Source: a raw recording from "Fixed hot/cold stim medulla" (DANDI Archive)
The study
The authors image neurons in live larval zebrafish by two-photon microscopy while the water flowing past is warmed and cooled, to ask how the medulla represents hot and cold.

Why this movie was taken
It is one of many recordings, not chosen for what it shows. Optical planes were recorded one after another, each during its own run of the same roughly 18 min sequence. This is plane index 12 of fish 91 (6 days post fertilisation, nac -/-; Elavl3-H2B:GCaMP6s), aimed at the medulla; neighbouring regions may be included. Each small spot is a neuronal nucleus, brighter when its neuron is active. One grey panel, 0.893 µm per pixel (about 400 µm across), 0-1068 s in 171 frames. Water starts near 24.6 °C. Cooling: 32-80 s (to 19.5), 168-197 s (slight, to 28.4), 310-415 s (to 19.5), 734-813 s (to 25.7), 869-927 s (to 19.0), 1025-1053 s. Warming: 80-108, 141-168 (to 29.5), 197-227 (to 32.5), 499-548 (to 24.2), 624-665 (to 30.7), 972-1011 (to 27.1) and 1053-1068 s. Holds or slow drifts lie between; times are approximate. Each frame averages 6.3 s, hiding faster events; smoothed, fixed contrast, no motion or bleaching correction; focus may drift, and orientation may be rotated or mirrored.

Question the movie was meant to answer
Does the fluorescence of nuclei in this plane change with water temperature, and if so, which nuclei and when?

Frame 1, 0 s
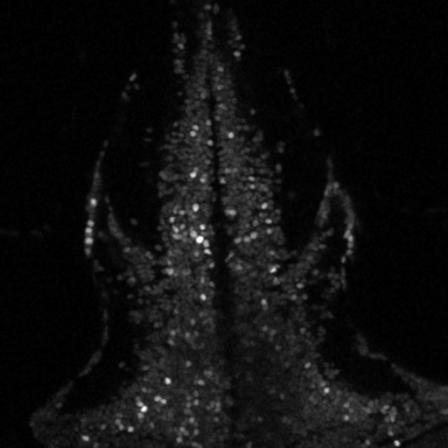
The plane cuts through the larval hindbrain, where thousands of neurons pack two columns on either side of a dark midline, probably the ventricle or the seam between the halves. The tapering end is probably the caudal medulla running toward the spinal cord, and the broad end more rostral hindbrain. The dark flanking areas, edged by thin strips of nuclei, are probably neuropil, where axons and dendrites carry no nuclear label.

In larval zebrafish, trigeminal and other somatosensory neurons detect skin temperature and send axons into the hindbrain. Earlier work found hindbrain neurons there that follow heat level or its rate of change and feed circuits for swimming and turning. When a neuron fires, calcium enters and reaches the nucleus, where H2B-GCaMP6s brightens and then fades over seconds, so brief bursts are blurred. The cooling and warming will test which neurons follow cold, heat or the change itself.

The water is now near 24.6 °C, before the first cooling. Most nuclei are dim, with scattered bright ones beside the midline at mid-length and laterally at the broad end. These may be spontaneously active neurons, or cells with more indicator; one frame cannot separate them. The dimmer half at the broad end probably reflects a tilted plane, not quieter neurons.

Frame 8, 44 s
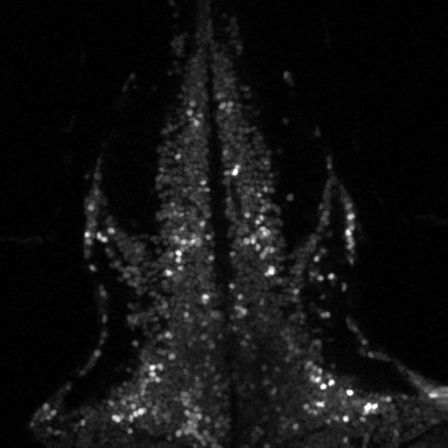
A small set of hindbrain neurons probably begins responding as the water cools, about 12 s into the ramp. Between 31 and 44 s, with the anatomy nearly steady, nuclei brighten in the lateral clusters of the broad end on both sides, and a few beside the midline just rostral to mid-length join them. The rough bilateral symmetry fits skin cold input reaching both halves of the hindbrain, but spontaneous or movement-related firing could look the same. Some lateral nuclei were already bright at 25 s, so cooling cannot explain all of their signal.

Most of the difference from the first frame arose before cooling: nuclei and flanking strips were replaced by different ones during the first 25 s, because the focal plane shifted. The bright cells at 0 s therefore cannot serve as a baseline for these. The paired bright nuclei at mid-length lit up before cooling, and the left one is fading by 44 s, which argues against a simple cold-level signal there.

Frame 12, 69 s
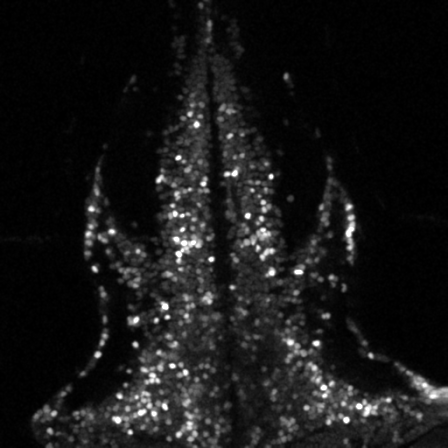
Cooling is now accompanied by a broad, bilateral recruitment of hindbrain neurons, far larger than the small response at 44 s. It builds steadily rather than after a pause: of about 520 nuclei that can be followed, roughly 60 are clearly brighter than before cooling at 44 s, 165 at 57 s and 255 at 69 s. The lateral and medial clusters of the broad end lead, and both columns and the mid-length band join. Several lateral cells go from dim to among the brightest within a frame or two and stay bright.

Because the first neurons joined 6-12 s into the ramp and others keep joining as the water falls by about 0.1 °C each second, the cells probably differ in cold threshold, or accumulate input and nuclear calcium at different rates. An early start is also compatible with a response to the rate of cooling. Arousal or swimming driven by cold could recruit so many cells too.

The response is selective: about half of the nuclei, including most at the caudal tip, have not clearly changed, and a few lateral nuclei fade. The caudal tip's outline changes slightly, so some individual differences may come from focus drift, though this hardly explains the widespread brightening in otherwise steady anatomy.

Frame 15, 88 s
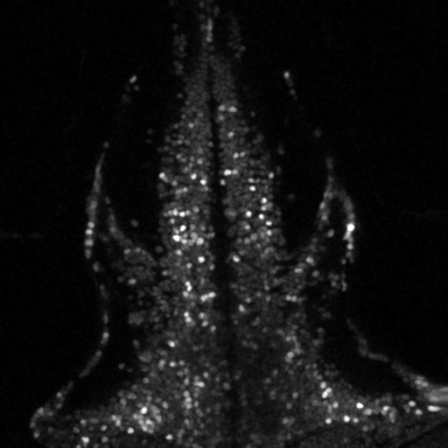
The broad cold-associated response makes its largest single step at 75 s, late in the ramp, and then collapses as the water turns from cooling to warming at about 80 s. At 75 s the caudal columns, the mid-length band and the medial neurons just rostral to it all brighten together, more strongly in one column, with water near 20 °C. By 88 s both columns and the lateral clusters are much dimmer. From 82 to 88 s the same nuclei can be matched and most fade, so firing probably dropped near the reversal, with calcium clearing over seconds.

The water is still cool, so the early fade argues against a signal that simply holds cold level. It fits neurons needing both a low temperature and ongoing cooling, or a fading arousal or swimming state.

Two neurons flanking the midline just rostral to the band follow a later course: they rise steeply at 75 s, peak at 82 s and are still bright at 88 s, when most others have faded. Since their rise began while the water was cooling, they look like late joiners rather than warming-responsive cells. Neighbouring nuclei and the flanking strips also changed after 75 s, suggesting a focal shift that accounts for some of the earlier loss.

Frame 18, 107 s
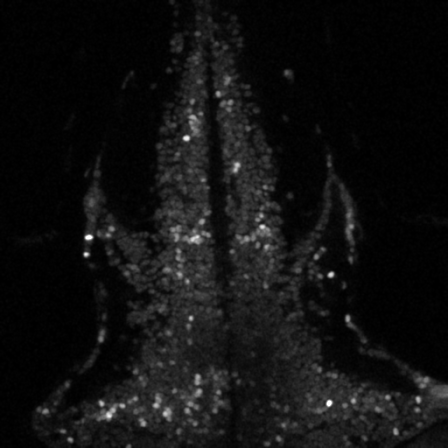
The cold-associated activity keeps draining from the hindbrain as the water warms. Between 88 and 94 s the same nuclei can be matched, and most dim together in both columns and the lateral clusters. This strengthens the case that the drop is real, with firing already low and nuclear calcium being cleared over several seconds. By 107 s, about 27 s into warming, no comparably broad population has lit up, so warming to this point does not simply replace the cold response with an equally large one.

A bilateral band of nuclei at mid-length stays relatively bright, as do scattered cells at the broad end. These may be neurons with sustained firing or slower decay, or cells with more indicator.

From 101 s, and more so at 107 s, the focal plane shifts: the caudal tip fills with nuclei and the flanking strips change. The isolated bright cells in the caudal column and lateral region therefore cannot be called warming-responsive.

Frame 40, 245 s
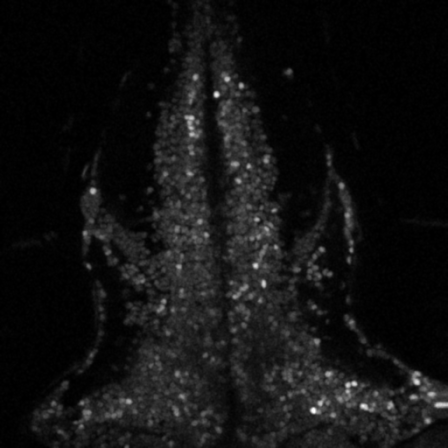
Warming recruits hindbrain neurons twice in this stretch, weakly and then strongly. As the water warms to 29.5 °C, two mirrored groups of nuclei in the rostral tissue roughly double by 157-170 s, with a cluster at mid-length, and fade by 182 s as the water cools slightly; few other neurons join. The hindbrain is quietest near 201 s. From 207 s, on the way to 32.5 °C, the same mirrored groups light up again, and by 214-220 s many nuclei have brightened in both columns, in matched clusters just rostral to the mid-length band; one caudal column responds more strongly. The mirrored groups are therefore good candidates for warming-responsive neurons, while the wider population may need hotter water or a larger rise. Heat-driven arousal or swimming could also recruit them.

By 232-245 s the mirrored groups and most other neurons have dimmed, although the water is still hot, which suggests adaptation or a response to ongoing warming rather than stored heat level. Some neurons in one mid-length cluster persist, and lateral rostral cells on that side are brighter.

The mid-length band is about as bright at 107-132 s as before the first cooling, so this is probably its ongoing activity near 24.5 °C rather than leftover calcium; it fades during the milder warming. Focus shifts, clearest around 132 s, limit single-cell claims but hardly explain the symmetric surge.

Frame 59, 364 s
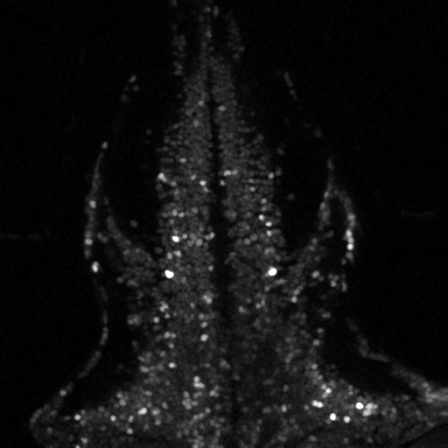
A third broad recruitment of hindbrain neurons is building during the long cooling ramp. After a brief rise at 251 s activity drains further, reaching near quiet by 302 s, and 327-339 s remains quiet, up to about 30 s into cooling. By 346 s the lateral rostral clusters brighten on both sides; by 364 s many more nuclei are bright, including medial rostral cells, scattered cells in both columns and a striking mirror-image pair at mid-length that began to brighten at 346 s.

The first cooling recruited neurons within about 6-12 s; here the first join only after some 30-36 s. If the ramp is linear the water is then near 27.5 °C, still warmer than when that earlier response appeared, so no fixed time or single low temperature fits both. The earliest neurons may need the water to fall below the high twenties, or a sufficiently large drop from recent warmth. Cooling-driven arousal or swimming remains possible.

A small row of nuclei spanning the midline stays bright from 264 to 302 s and mostly fades by 327-346 s, perhaps reflecting warmth.

Between 346 and 364 s the caudal tip and flanking strips change, so a focal shift may explain some newly bright cells, but the lateral onset precedes the largest shift.

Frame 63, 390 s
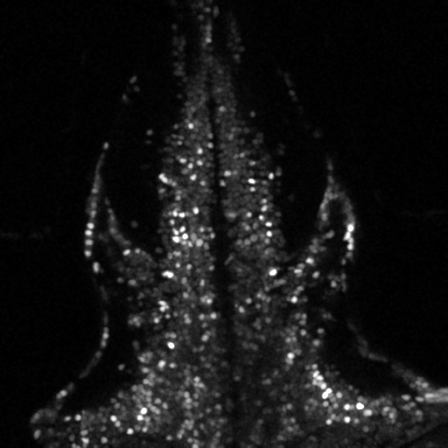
The hindbrain's cooling response is growing in both extent and strength. With the anatomy nearly steady, a lateral rostral cluster on one side strengthens by 377 s. Between 377 and 390 s clearly brightened nuclei rise from about 200 to about 290 of some 520 followed, including a tight mid-length cluster in the opposite column, more nuclei caudal to it in both columns, and lateral cells on both sides. Caudal and medial neurons had already begun joining by 364 s, so this is a graded spread rather than a lateral stage followed by a separate caudal one. The long build-up probably combines neurons joining successively with nuclear calcium accumulating under continued firing.

If the ramp is roughly linear, the water passes from about 24 to 22 °C here, close to the range in which the first cooling's response grew. Neurons therefore probably differ in the temperature, or the drop from warmth, at which cooling drives them. Growing arousal or swimming remains an alternative.

The mirror-image pair stays among the brightest cells throughout; each nucleus looks somewhat smaller at 390 s, and the left one elongates as a neighbour lights up. A slight focal shift could explain that, and some newly bright cells, but not the growth already visible by 383 s.

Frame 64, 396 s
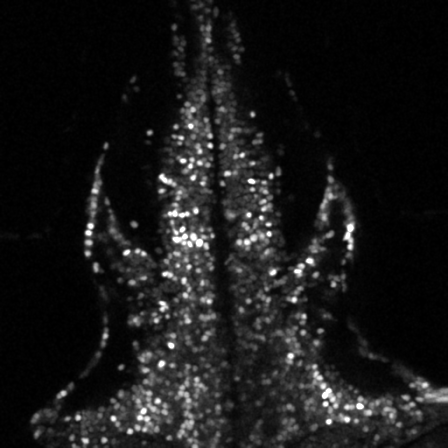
The cooling response jumps within a single frame as neurons at mid-length and farther caudal strengthen together: average fluorescence across the hindbrain rises by about 30%, and more in the caudal columns. A transverse row of relatively large nuclei goes from dim or moderate to among the brightest in one column, and its counterpart across the midline roughly doubles, while many caudal nuclei and a few isolated lateral cells brighten. The same nuclei can be matched in both frames, so a focal shift hardly explains this, though slight changes at the caudal tip leave single cells there uncertain.

Such synchrony suggests a shared drive: probably a cold threshold near 22 °C if the ramp is linear, or a bout of swimming or arousal. The large nuclei might belong to reticulospinal or other premotor neurons, but nothing here identifies them.

The lateral rostral clusters, which led the response, gain least, by something under a fifth. The mirror-image pair shrinks a little more but remains among the brightest cells, so it does not share the step; slight focal change could contribute to that.

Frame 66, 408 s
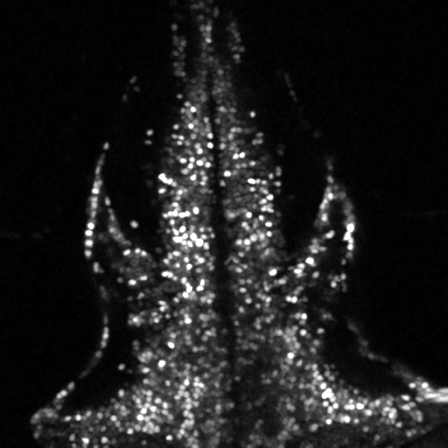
The cooling response reaches its maximum as the ramp nears its end. A second large step at 402 s again lifts every region, and 408 s adds little more. Medial neurons just rostral to the transverse row of large nuclei now join: in the column with the stronger row several brighten by 402 s and rise further by 408 s, and across the midline a scatter of medial nuclei follows more weakly, clearest at 408 s. Among them, two neurons flanking the midline are only now beginning to rise, well after most others. The caudal tip and flanking strips barely change, so real calcium increases explain this better than a focal shift.

The large-nucleus rows stay bright on both sides, each softening slightly by 408 s, and a few lateral rostral cells fade while neighbours rise. The population is therefore not simply gaining calcium everywhere; cells probably differ in threshold, adaptation or decay.

If the ramp is linear, the water is near 20-21 °C, close to the level at the first cooling's surge. That supports a cold-level component for this wider group, although ongoing cooling, slow integration or sustained motor activity could also add to it.

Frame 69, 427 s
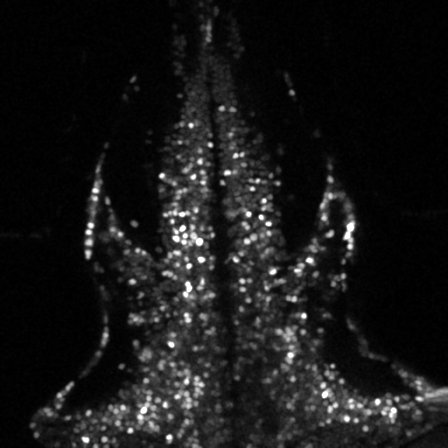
The wider cooling response drains as the ramp ends at about 415 s. Many nuclei in both columns dim slightly by 415 s and further through 421 and 427 s, most clearly in the caudal columns and in the isolated lateral cells that lit up at 396 s; by 427 s the hindbrain has lost about a quarter of its peak brightness. This gradual loss fits firing that has fallen while nuclear calcium clears. With the water near its coldest, it weakens the 408 s case for a purely cold-level signal in these neurons and favours an added dependence on ongoing cooling, though adaptation or the end of a motor or arousal bout could look alike. After the first cooling the drop coincided with rewarming; here it begins without a warming ramp.

Several large nuclei in the stronger row, some neighbours and part of the lateral rostral clusters stay bright, but they too have lost a quarter or so, so sustained firing cannot yet be told from slow decay. The left cell of the mirror-image pair fades at 427 s. Two neurons flanking the midline just rostral to the row go the other way, holding or still rising while their neighbours fall. The caudal tip and flanking strips shift slightly, so focus could contribute to small changes there.

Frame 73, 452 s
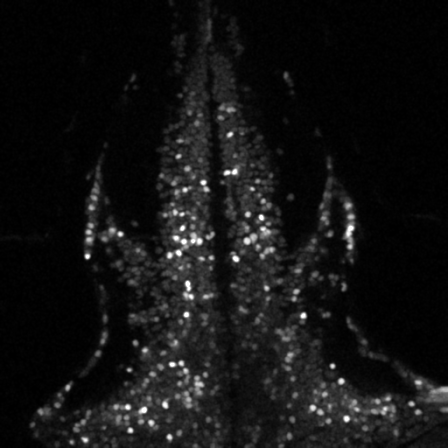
The hindbrain is settling from its broad cooling response into a smaller set of persistently bright neurons while the water is held near its coldest. Rostral medial and lateral nuclei and many caudal ones keep dimming, by roughly a quarter to a third from 427 to 452 s, as expected if their firing has dropped and calcium is clearing. In contrast, bilateral mid-length clusters, including several large nuclei, remain bright about 37 s after the ramp ended, and on one side do not dim at all. Because their neighbours have faded over the same time, ongoing firing is more likely than slow decay, making these the best candidates so far for a cold-level signal. They lie near the mid-length band that stayed bright after the first cooling, though I cannot match individual cells that far back.

The neurons flanking the midline just rostral to the large-nucleus row run late. One, rising since 402 s, is still climbing and peaks at about 452 s; its counterpart has been bright since 408 s and begins to fade after 440 s. A third, beside the midline, strengthens slowly. They might respond late to strong cold. The mirror-image pair goes dark by 440-446 s, although the water is still cold. The flanking strips and caudal tissue also shift, most clearly by 446 s, so focus could contribute to some losses.

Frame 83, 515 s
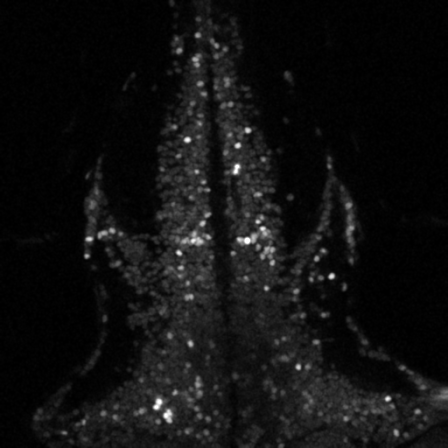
The hindbrain holds a cold-dependent pattern through the plateau and loses it once rewarming starts. Around the transverse row of large nuclei, clusters on both sides are still bright at 496 s, about 80 s after cooling ended. Rostral and caudal neurons stop fading near 465 s and level off. In a nearly identical plane at 25 s, in 24.6 °C water, band nuclei averaged about 60% of their present brightness and caudal, medial and lateral rostral nuclei about 65-70%, so a spread of neurons, strongest in the band, probably fires with cold level. Dim nuclei differ much less, so a general optical change does not account for it.

Between 503 and 521 s many matched nuclei dim together, as expected if rising temperature removes their drive; the central large nuclei on one side fade least, and nuclear calcium lags firing. If the ramp is linear this happens below about 21 °C, colder than the 22 °C at which many were recruited, so the direction of change probably matters too.

The late neurons flanking the midline fade by 459-465 s, in steady cold and before the focal shift, which fits adaptation; the third, beside the midline, stays bright until rewarming. An isolated lateral neuron and a rostral cluster brighten by 496 s, before warming, so warmth cannot be their trigger. Focus shifts fill the caudal tip with nuclei from 471 s, leaving cells there uninterpretable.

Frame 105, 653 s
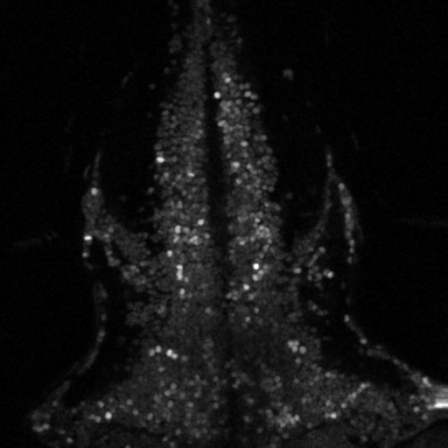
The cold-plateau activity has gone, and a bilateral warming response emerges. At 609-628 s, in planes fairly close to that at 515 s, nuclei around the mid-length transverse row average less than half their cold-plateau brightness, although part of one side's cluster and an isolated lateral neuron remain bright. With the water held near 24 °C, this supports a cold-level signal in that row, though slow adaptation could contribute. Focus differs at 540-584 s, so brief appearances then are ambiguous; a rostral pair on one side brightens during the hold, without a warming trigger.

At 628 s most neurons are still quiet. The mirrored rostral groups seen at 157-170 and 207-220 s begin to brighten at 641 s, about 16 s into warming and near 27 °C if the ramp is linear, and by 653 s have roughly tripled. Matched clusters just rostral to mid-length have joined, and one caudal column is stronger. The plane at 653 s is close to that at 163 and 220 s, so this third repeat, in the same place on both sides, makes the mirrored groups convincing warming-responsive neurons. They do not need water above 30 °C; the wider clusters may depend on how far it warms. Another focal shift limits other single-cell claims, and arousal or swimming remains possible.

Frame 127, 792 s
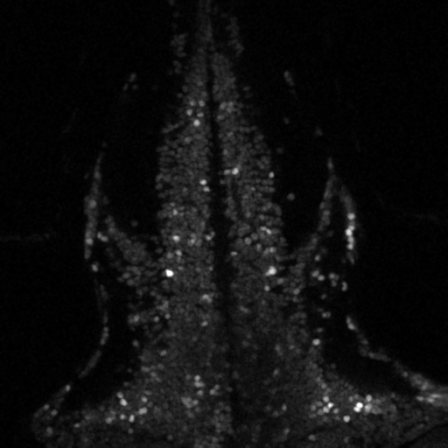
The hindbrain's heat response fades under sustained warmth, and a smaller cooling response follows. The mirrored rostral groups peak at 653-660 s, while the water is still warming, and are nearly back to rest by 678 s, about 13 s after warming ended; by 697 s one persistent mid-length cluster has faded too. With the water near 31 °C, this strengthens the case for warming-dependent or adapting responses over a heat-level signal.

Cooling begins near 734 s. The mirror-image pair at mid-length first shows at 767 s, dims, and is very bright by 792 s; lateral rostral clusters are active on both sides from about 785 s, resembling 346-364 s. If the ramp is linear the water is then at 27-28 °C, about where the first neurons joined in the long, faster ramp. A similar temperature at a different delay suggests these neurons respond once water cools below the high twenties after warmth, rather than after a fixed time. The wider mid-length and caudal wave is absent, consistent with its needing colder water, though this ramp is also slower.

One lateral rostral cluster was already brightening by 697-722 s, so cooling did not start its activity. The caudal tip and flanking strips shift, especially by 792 s, so focus may contribute to individual gains, including the pair.

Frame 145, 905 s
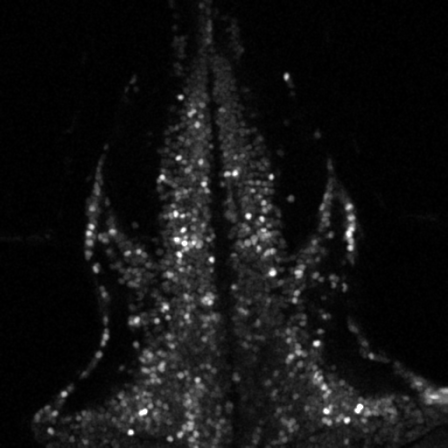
A broad cold-associated response returns during the faster cooling, which starts near 24.5 °C after a slow drift. Lateral rostral activity fades by 829-848 s after the slower ramp ends. Neurons begin brightening again at 880-886 s, 11-17 s into the ramp, first in rostral lateral clusters and then near mid-length. By 905 s, 36 s into the ramp, over 200 of some 500 nuclei followed are clearly brighter, across both columns, with one caudal column stronger and the mid-length band prominent on both sides.

The short delay resembles the first cooling, which also began from about 24.5 °C, and not the long ramp from hot water. If the ramp is linear, the water is near 21 °C, similar to the first wave and the 396 s jump despite different delays. This strengthens the case that many neurons need a low temperature, perhaps together with ongoing cooling, although swimming or arousal remains possible.

The mirror-image pair dims at 810 s, returns at 817-829 s, weakens at 848 s and is bright again at 867 s, before cooling resumes. A pair in the same place was bright before the first cooling too, at 6-25 s, so a steady 24-25 °C can sustain it and active cooling is not required; intermittent firing or focus could explain its flickering. Flanking and caudal tissue also changes, limiting single-cell claims there.

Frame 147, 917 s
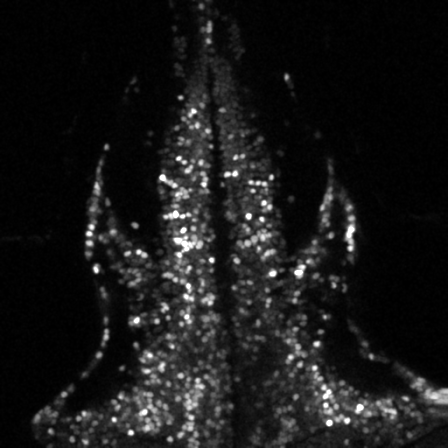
The cooling response jumps and then peaks late in the ramp, repeating the course of the long cooling. At 911 s clearly brightened nuclei rise within one frame from about 215 to 330 of some 500, and average fluorescence by about a third, much as at 396 s. The mid-length band with its transverse rows of nuclei strengthens on both sides, and one lateral cell group at the same level rises sharply. A chain of medial neurons just rostral to the band, in the stronger column, begins brightening at 911 s and rises further by 917 s, while a sparser, weaker set follows across the midline, including two cells flanking the midline that start only now.

This closely matches 396-408 s, in the same order. If the ramp is linear, the water is now near 20-21 °C, as it was then, although this ramp is shorter and started cooler. That favours cells with successively colder thresholds, perhaps with ongoing cooling, over a chance swimming bout; a repeatable cold-driven arousal remains possible.

A few lateral rostral cells dim meanwhile, so the gain is selective. Most nuclei can be matched, but extra bright nuclei at the caudal tip suggest a slight focal shift there.

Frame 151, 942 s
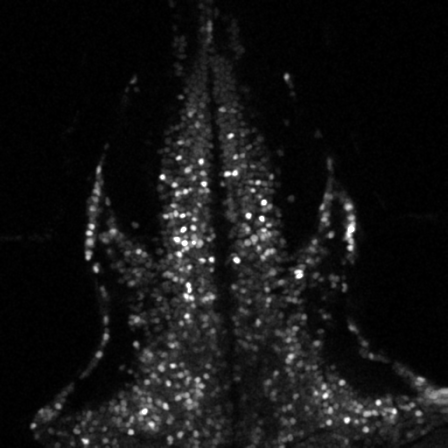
The cooling response drains as the ramp ends near 927 s, leaving a smaller set of persistently active neurons, as after the long cooling. Most rostral lateral and medial nuclei, many caudal ones and the isolated lateral cells dim progressively from about 924-930 s, though the water is still near 19 °C; by 942 s the hindbrain has lost about a quarter of its peak brightness. This repeat strengthens the case that part of the wider wave needs ongoing cooling or adapts quickly. Large nuclei in the mid-length band and a few cells in the medial chain rostral to it stay bright at 942 s. Only 15 s into the hold, slow calcium clearance could still contribute.

Two neurons flanking the midline just rostral to the band rise from 917 s, reach full brightness by 924-930 s as neighbours fade, and one of them is undiminished at 942 s while the other has begun to dim. They match in position the late neurons of 75-88 and 402-452 s, so a late response to strong cold has now appeared in all three strong coolings. A third, beside the midline, was already bright by 905 s and stays so. A caudal nucleus brightens by 936 s, but slight focal change could contribute there.

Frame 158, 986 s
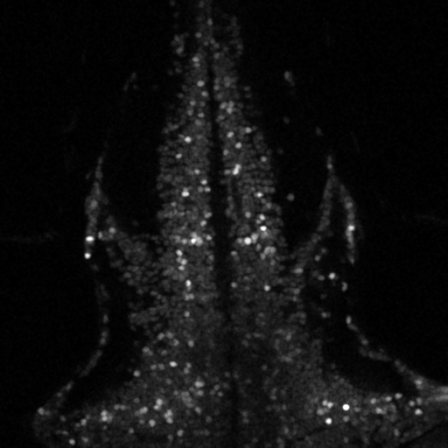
The hindbrain again holds a cold-dependent pattern through the cold hold, then loses it soon after rewarming begins. Large nuclei and neighbours in the band remain bright on both sides at 974 s, about 47 s after cooling ended, and the caudal columns have not dimmed since 942 s. Many rostral neurons have faded from the wave's peak, yet in a closely similar plane at 867 s, before cooling, the band, caudal and rostral nuclei were all about half as bright as at 967-974 s. The cold-level signal is therefore strongest in the band but not confined to it.

By 980 s, and much more by 986 s, most matched nuclei dim together, with the central large nuclei fading least, as at 503-515 s. This repeat strengthens the case for firing driven by cold level. However, the fall begins with the water only near 19.5-21 °C, no warmer than when these neurons were recruited on cooling, so rewarming itself probably hastens it. The flanking strips dim too, so an optical change may exaggerate it.

One late neuron flanking the midline weakens by 955 s and the other by 961-967 s, still in the cold, which fits adaptation. A gradual focal drift between 948 and 974 s replaces some nuclei and fills the caudal tip. Isolated lateral cells that appear with it precede warming, so they cannot be called warming-responsive. No broad heat response is visible yet.

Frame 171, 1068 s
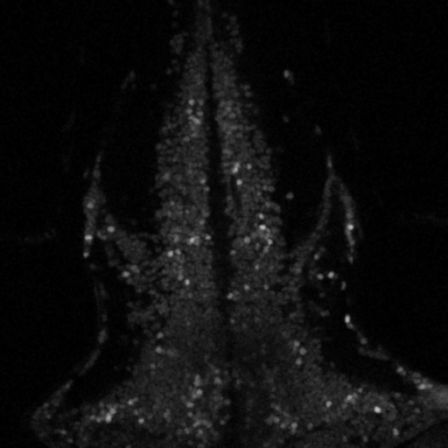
The hindbrain's cold-level activity has drained, and a smaller warming response appears. Mid-length large nuclei are still moderately bright at 999 s but much dimmer by 1030 s. At 1068 s, in a plane fairly close to that at 986 s, the band has only scattered bright cells, again consistent with cold-driven firing.

The mirrored rostral groups, well rostral to the band, strengthen from 999 s and double by 1011 s as warming finishes, are back to rest during the hold and cooling at 1018-1055 s, then reappear only faintly by 1068 s, about 15 s into the last warming and clearer on one side. They lie where mirrored groups rose at 157-170, 207-226 and 641-666 s, so they have now followed each warming into the high twenties or above, and faded each time once it stopped. That makes them the most reproducible warming-responsive neurons here. Paired cells at the lateral edges of the caudal columns appear only at 1011 s. Streaked nuclei at 999-1011 s indicate tissue motion, perhaps from swimming, so arousal remains possible, and focus shifts at 1030-1055 s could exaggerate the dimming.

The final cooling, to only about 25.4 °C, evokes no broad wave, as expected if that wave needs colder water.

